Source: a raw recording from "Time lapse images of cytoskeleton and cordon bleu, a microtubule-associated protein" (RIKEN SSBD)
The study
The authors ask how microtubules affect condensate formation and actin assembly by Cobl (cordon-bleu), an actin nucleator, at epithelial junctions. The dataset combines live-cell recordings with cell-free assays using purified proteins.

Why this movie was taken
It is one of the live-cell recordings of Cobl; its exact role in the figure is not stated. Mouse mammary epithelial Eph4 cells transiently express full-length mouse Cobl tagged with EGFP (grey). Untransfected cells carry no label, so neighbouring cells may be present but unseen. Actin, microtubules and junctions are not labelled, and no treatment is recorded. Spinning-disk confocal, single panel, 25 frames 10 s apart (0 to 240 s); 0.13 µm per pixel, field 133 µm across. Images were binned 2x2 and lightly smoothed. One fixed log-like contrast shows dim and very bright cells together, so brightness differences are strongly compressed. There is no bleach or drift correction: loss of signal may be bleaching or a focus change, and movement may be stage drift. Events shorter than 10 s are missed.
Question the movie was meant to answer (inferred): where is EGFP-Cobl located in live epithelial cells, and does its distribution change over four minutes?

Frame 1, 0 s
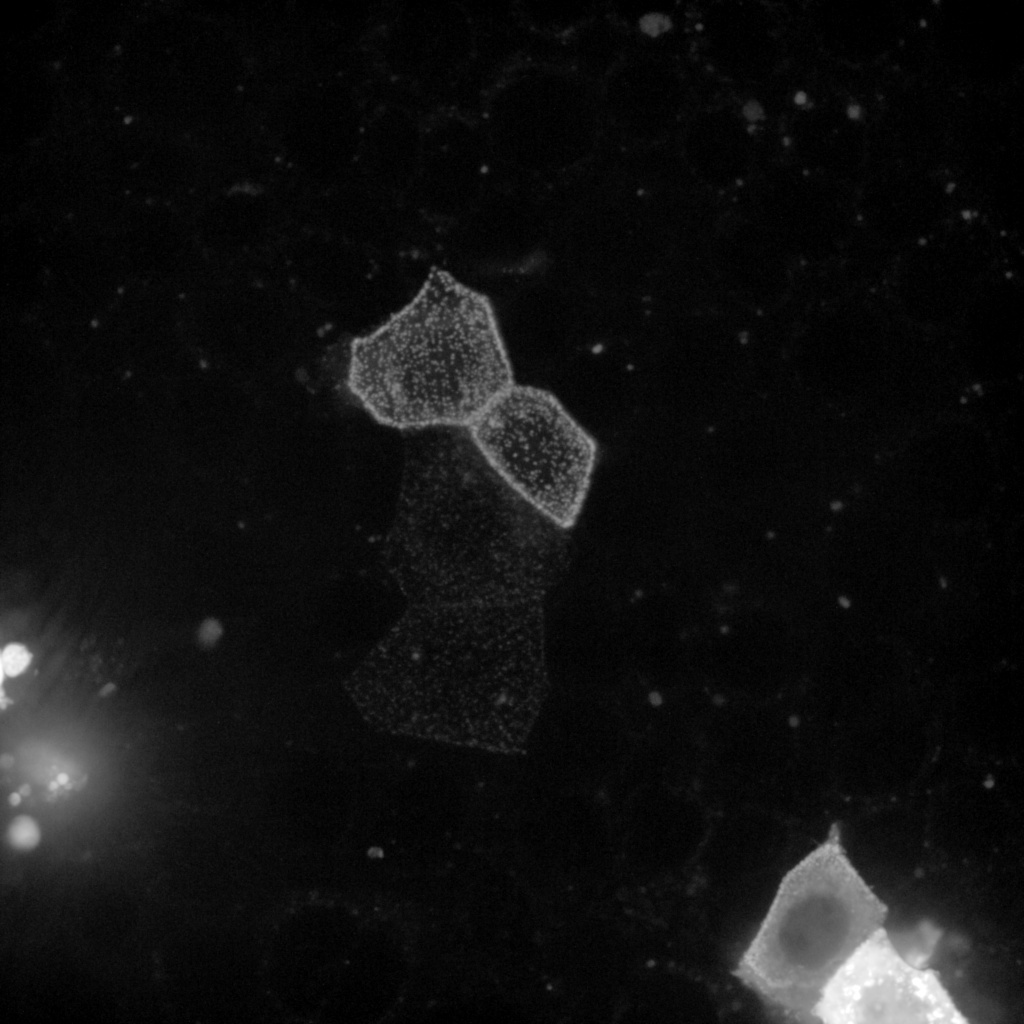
Cobl nucleates actin: in other work, its three WH2 domains bind actin monomers and together seed new filaments (PMC4559358), and in gut cells it is densest where microvilli root in the apical cortex (PMC7341751). Eph4 cells form a polarised sheet in which a junctional belt of actin ties neighbours together. The study asks how microtubules control whether Cobl gathers into condensates and builds actin there. With only EGFP-Cobl labelled, this movie can test where the protein sits and whether it stays there for four minutes.

At the start, two adjoining cells concentrate Cobl in a nearly continuous line along their borders and in many separate puncta, roughly 0.7 to 1 µm apart, across the face between them. The puncta cross a darker centre, probably the nucleus lying beneath, so the focal plane is probably near the apical cortex. They could be condensates, Cobl at microvillus bases or vesicles; shape alone cannot decide. Two dimmer neighbours carry similar, finer puncta with faint borders, so the pattern does not require high expression.

Elsewhere, a brighter cell fills its cytoplasm with Cobl around a dark nucleus, yet still has a brighter, grainy rim; overexpression probably exceeds cortical binding, or the section is deeper. Its brightest neighbour contains large aggregates. The glowing round bodies near the field's edge are probably out-of-focus, unhealthy or dead cells, and poor guides to normal Cobl behaviour.

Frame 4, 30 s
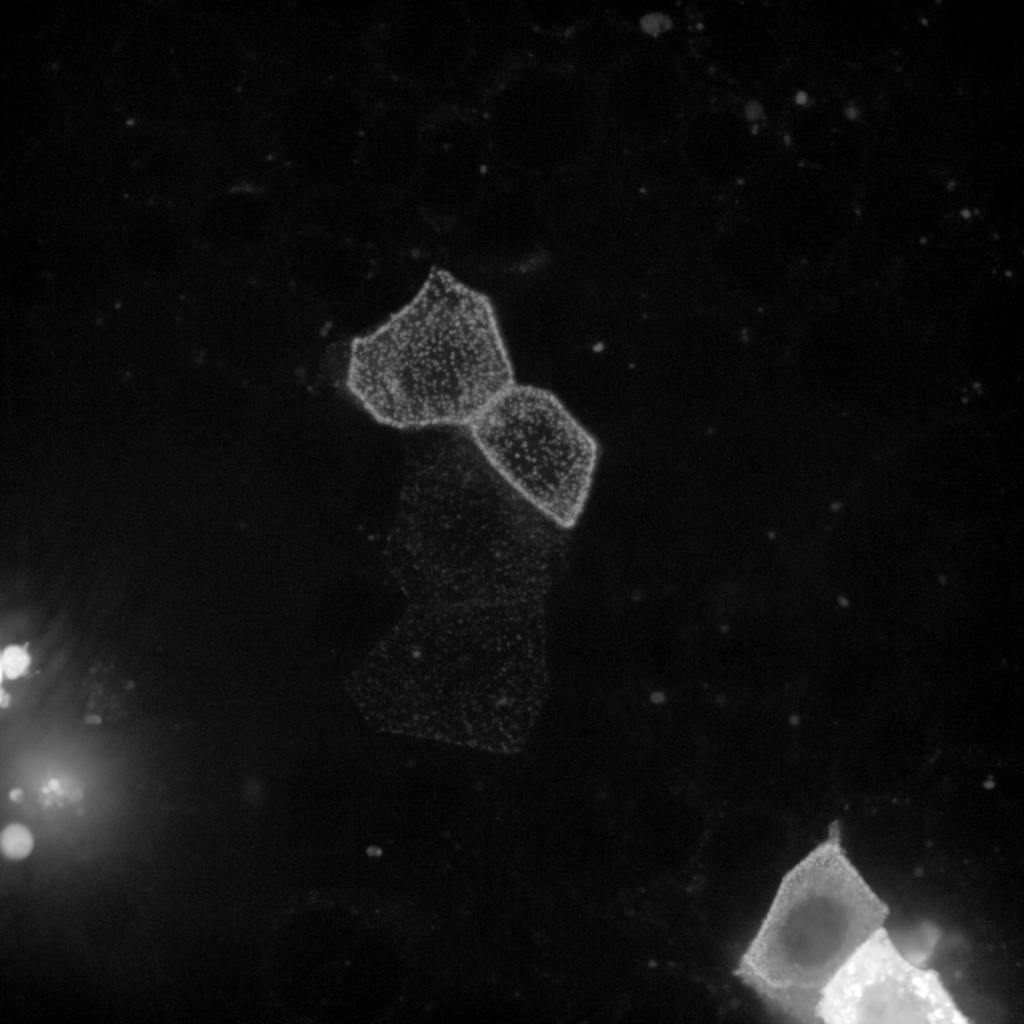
The Cobl pattern holds over these 30 s as a pattern, while its face puncta begin to shift. The two strongly patterned cells keep a nearly continuous line of Cobl along their borders and a dense field of puncta between. Neighbouring frames match almost exactly, but by 30 s the match across the face has loosened, because many puncta have moved by a few tenths of a micrometre or changed partners. This argues against wholesale relocation and for sites that sit in a slowly moving cortex. The lower patterned cell's border facing unlabelled cells also bows outward by about 0.3 µm. In the lowest of the dimmer cells, the largest punctum keeps its position, so it is probably anchored.

In the brighter cytoplasmic cell, the surface looks slightly grainier, while faint perinuclear rings and specks in the surrounding sheet fade. The focal plane has probably risen toward the apical side, so this is weak evidence for any redistribution of Cobl.

One round body travels about 20 µm and blurs while the attached cells stay put, so it is probably floating debris or a detached dead cell.

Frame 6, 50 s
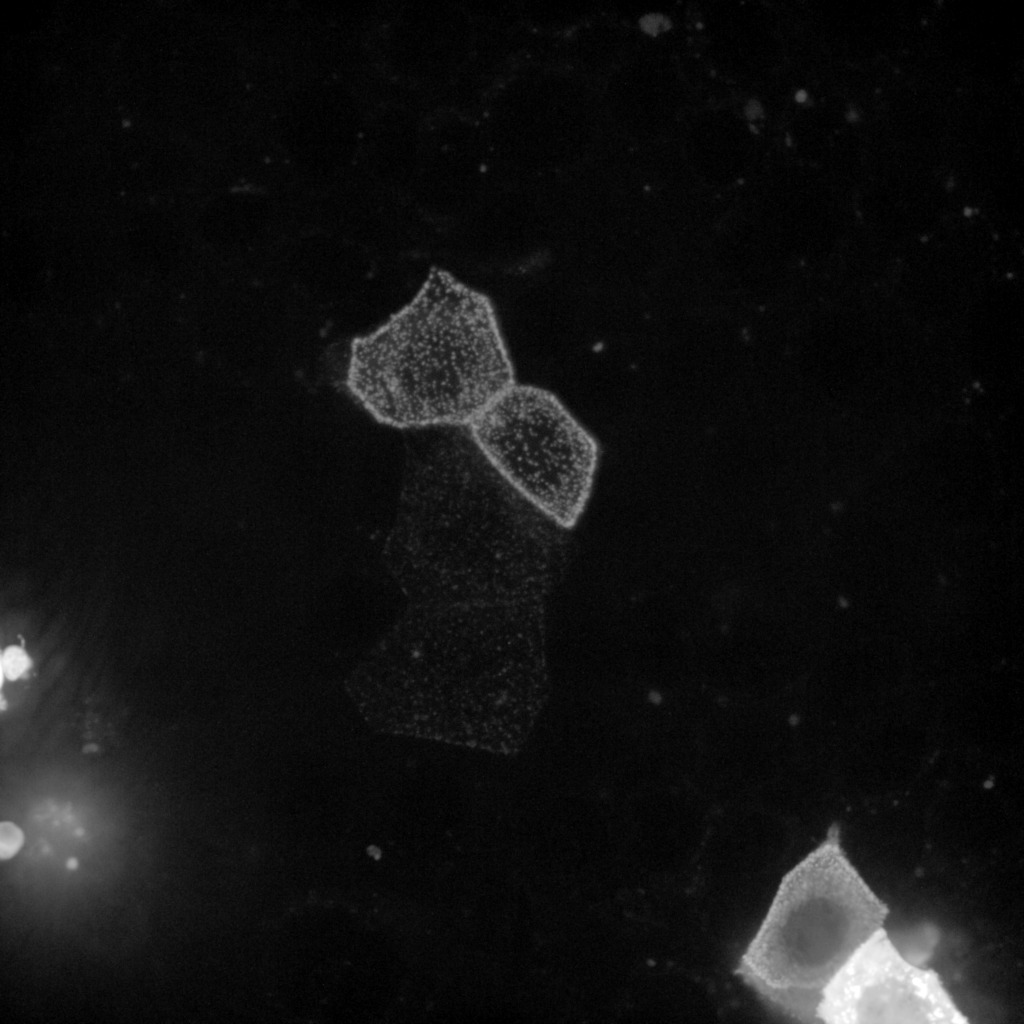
Cobl stays at the cortex for another 20 s. The two strongly patterned cells keep their border lines and a dense field of puncta, and the lowest dim cell's largest punctum is in the same place, which strengthens the case that it is anchored. Its second large punctum has instead become dimmer and more spread out. The border line persists without visible gaps, so any Cobl leaving the junctions is probably replaced locally or too little to see. The lower patterned cell's border facing unlabelled cells has now bowed out by about 0.4 µm, so Cobl follows a junction that is moving. The dim cells' finer puncta look slightly fainter, which bleaching or a small focus change could explain.

Faster movement is confined to the bright material near the field's edge. There, a faint cluster and the centre of the diffuse glow travel the same way along that edge, by about 4 and 6 µm, while one round body slides sideways, partly out of the field. The spots inside the glow spread apart, mostly after 40 s. Stage drift cannot explain this while the sheet stays still. These are probably loosely attached or dying cells carried over the sheet, so their spots should not be read as Cobl condensates moving or splitting.

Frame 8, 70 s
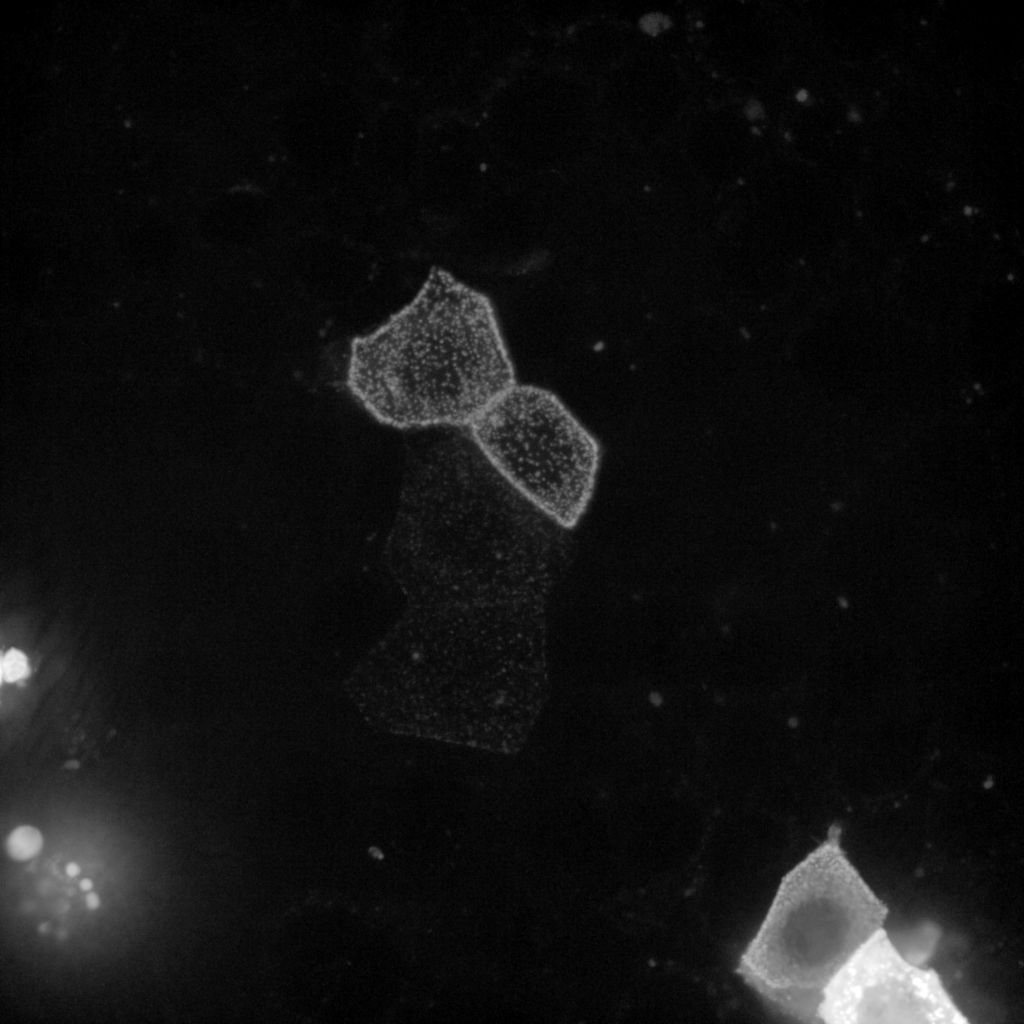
Cobl stays cortical, but the cortex that holds it is not still. The lower patterned cell's border facing unlabelled cells has bowed out by about 0.7 µm since the start, while its opposite border has moved by less than 0.3 µm, so part of the junction is being displaced rather than the whole cell drifting. Its Cobl line stays unbroken as it moves, which suggests that Cobl travels with the junction. A neighbour pulling or the apical face widening could do this. The face puncta keep their density but fewer match their starting places, whereas the largest punctum in the lowest dim cell has held position for 70 s. Finer puncta on one side of that cell are weaker, and one half of the border it shares with the other dim cell is fainter; a small focus change explains this at least as well as Cobl leaving.

The loose material near the field's edge keeps moving. The glow and its spots advance by about 6 µm along the edge, and the spots sharpen into round, bleb-like bodies. The round body that had slid outward comes back by about 2 µm, mostly after 60 s, and the bright body above loses its thin projection. A loose or dying cell drifting and turning fits this, so it still says little about Cobl condensates.

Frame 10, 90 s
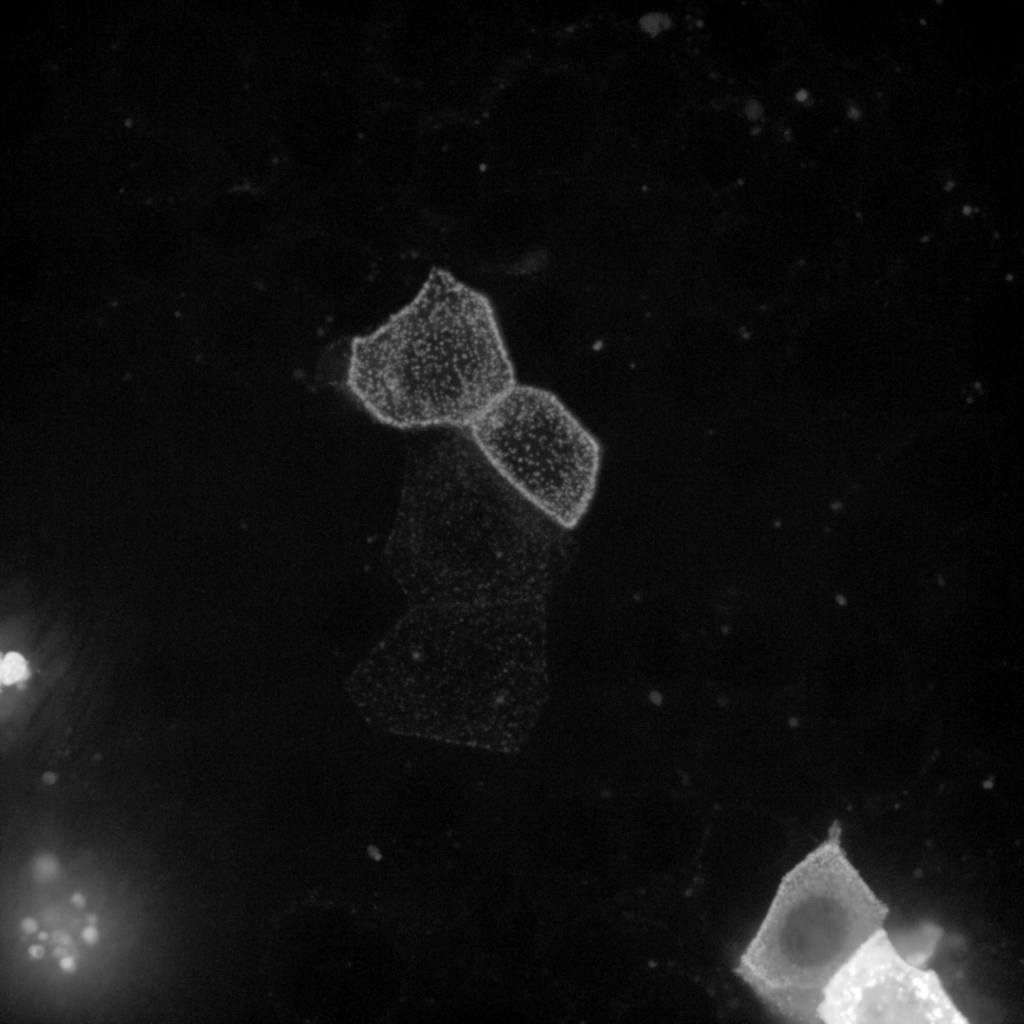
Cobl keeps its cortical layout in the attached cells through 90 s: the two strongly patterned cells retain continuous border lines and dense puncta, and the lowest dim cell's largest punctum remains in place. The finer puncta on the side of that cell where they had weakened are clearer again at 90 s, and the faint half of the border between the two dim cells, dimmest at 80 s, recovers as well. The cytoplasmic cell's surface grain recedes slightly over the same interval. A small focus shift therefore explains that dip better than lasting loss of Cobl. Meanwhile the lower patterned cell's border facing unlabelled cells continues outward, to nearly 0.9 µm from its starting line, with its Cobl line intact.

Near the field's edge, the large round body moves by about 4 µm, mostly after 80 s, and blurs as it leaves the focal plane. The whole glow advances by about 8 µm along the edge, and its smaller round bodies shift and come into view as a loose ring. This fits a loose, probably dying cell drifting over the sheet while it turns or blebs in three dimensions; the extra spots need not be newly formed.

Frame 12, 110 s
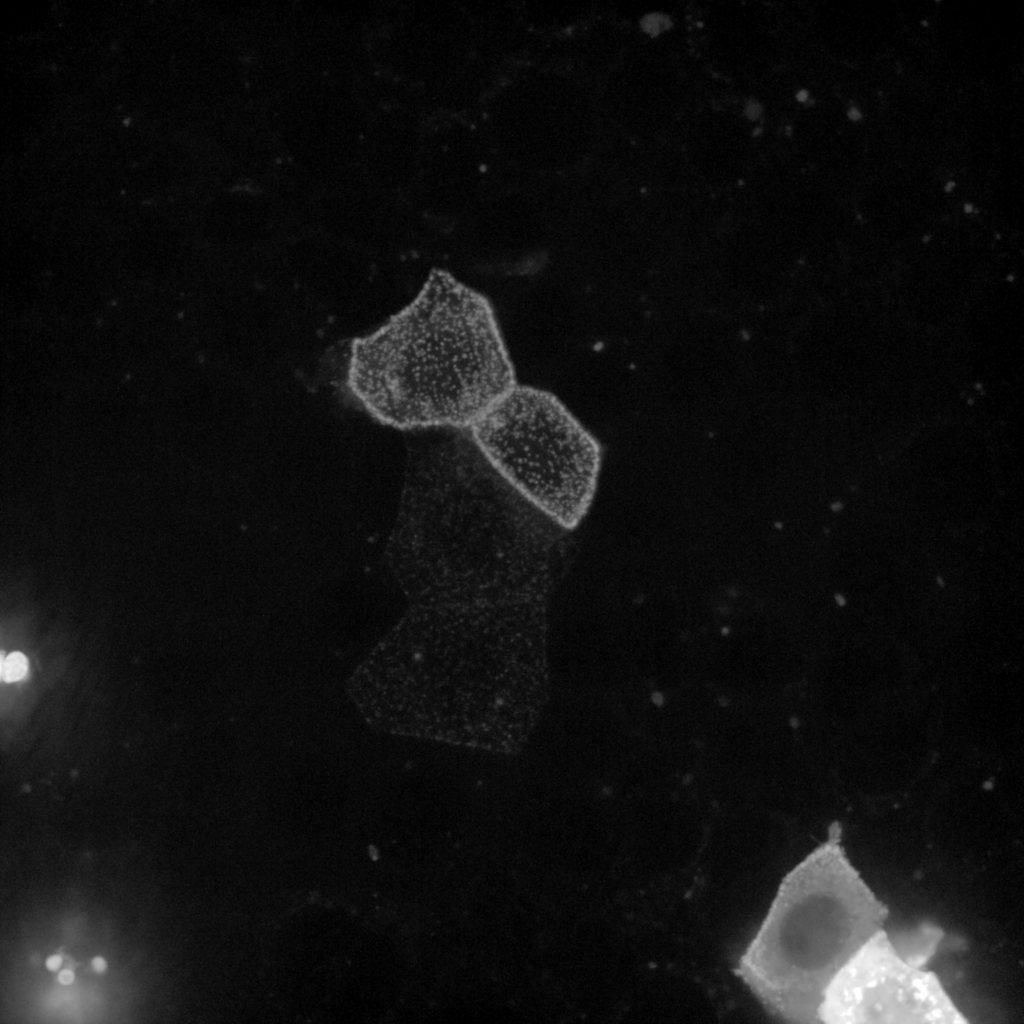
Cobl's overall arrangement in the attached cells persists over these 20 s, but its fine pattern keeps changing. The two strongly patterned cells still hold continuous border lines and dense face puncta. The puncta can be paired from one frame to the next, moving about 0.1 µm per step, yet their match to the starting pattern has dropped by roughly half. Slow rearrangement of this kind would suit puncta tied to microvilli, which in other epithelial cells move across the apical surface and turn over in 7 to 15 minutes (PMC10830128). The lowest dim cell's largest punctum is the exception and has kept its place for 110 s. The lower patterned cell's moving border is now about 1 µm out from where it began.

The loose cell near the field's edge keeps drifting. Its glow and round bodies continue along the edge in the same direction as before, the glow by about 7 µm, in steps across both 10 s intervals. The large blurred body moves the same way and is nearly gone by 110 s, leaving three sharp bodies. Rolling through the focal plane explains this better than bodies fusing or dissolving. The bright body above loses its small surface bumps and appears as two smooth lobes, probably blebs retracting or rotating out of view.

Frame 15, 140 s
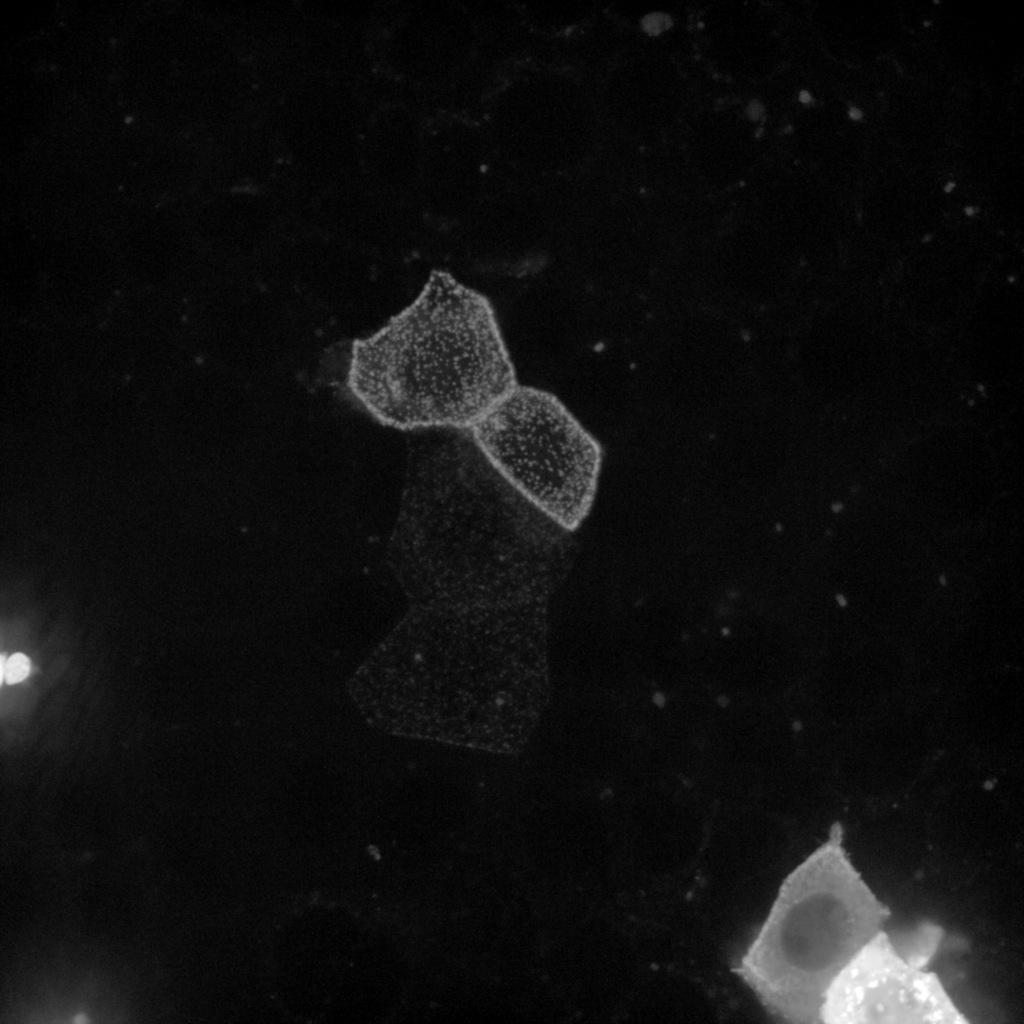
Cobl stays at the cortex through 140 s, and the moving junction comes to rest. The lower patterned cell's border facing unlabelled cells gains its last 0.2 µm by 120 s, reaching about 1.2 µm beyond its starting line, and then holds. Cobl lines it without a gap throughout. The two strongly patterned cells keep dense face puncta, and the lowest dim cell's largest punctum remains in place; the dim cells' finer puncta and edges are still as clear as at 110 s, with no sign of progressive loss. Turnover of molecules within these sites remains untested.

Beside the upper patterned cell, outside its far border, a faint Cobl-positive lobe a few micrometres wide keeps the outline and rim of tiny spots it has had since the start. Its signal barely changes over these 30 s. It is probably a thin protrusion or a sliver of another weakly expressing cell. The adjacent border line shows no gap, so the lobe gives no evidence that Cobl is leaving the junction.

The loose cell keeps moving outward, by about 6 µm over three steps, and its round bodies leave the field in turn until only one remains at the edge. They moved out of view; nothing shows that they dissolved. The bright body above regains a short point, consistent with continued blebbing or rotation.

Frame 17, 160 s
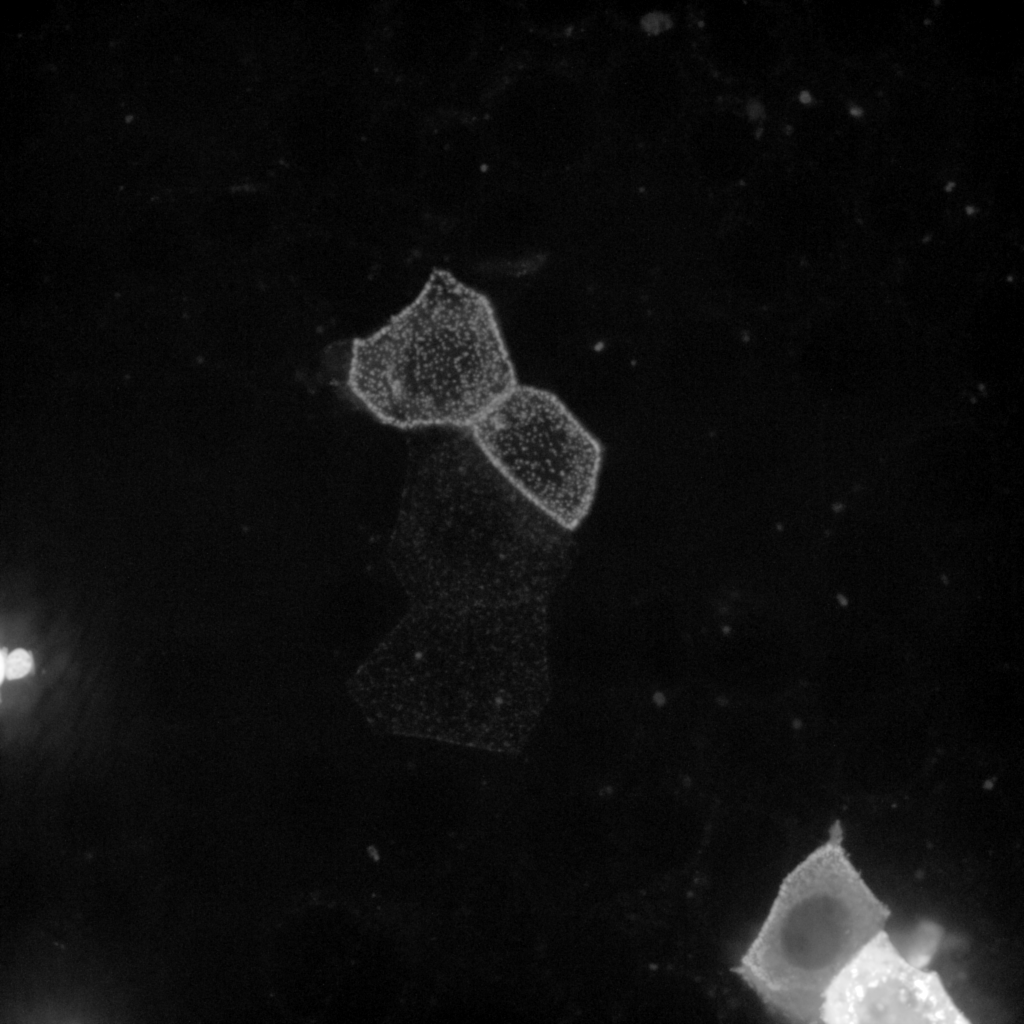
Cobl keeps its cortical arrangement through 160 s: both strongly patterned cells retain continuous border lines and dense puncta, the lower one's displaced border holds its new position, and the lowest dim cell's largest punctum is still in its original place. The dim cells' finer puncta and faint structures in the surrounding sheet weaken slightly, while the cytoplasmic cell's surface becomes a little grainier. These changes together fit a small rise of the focal plane better than Cobl leaving or condensing at the apical face.

The faint lobe beside the upper patterned cell persists with the same outline and nearly the same signal, so passing debris is unlikely. A thin protrusion or part of another dim cell remains possible, and the neighbouring border line is still intact.

The loose cell's last round body is a sliver at the field's edge at 150 s and gone by 160 s, leaving only its glow. The bright body above draws out a short tapered point at 150 s and is blunter by 160 s, with a tiny spot beside it. A thin process probably retracted, broke or tilted out of focus.

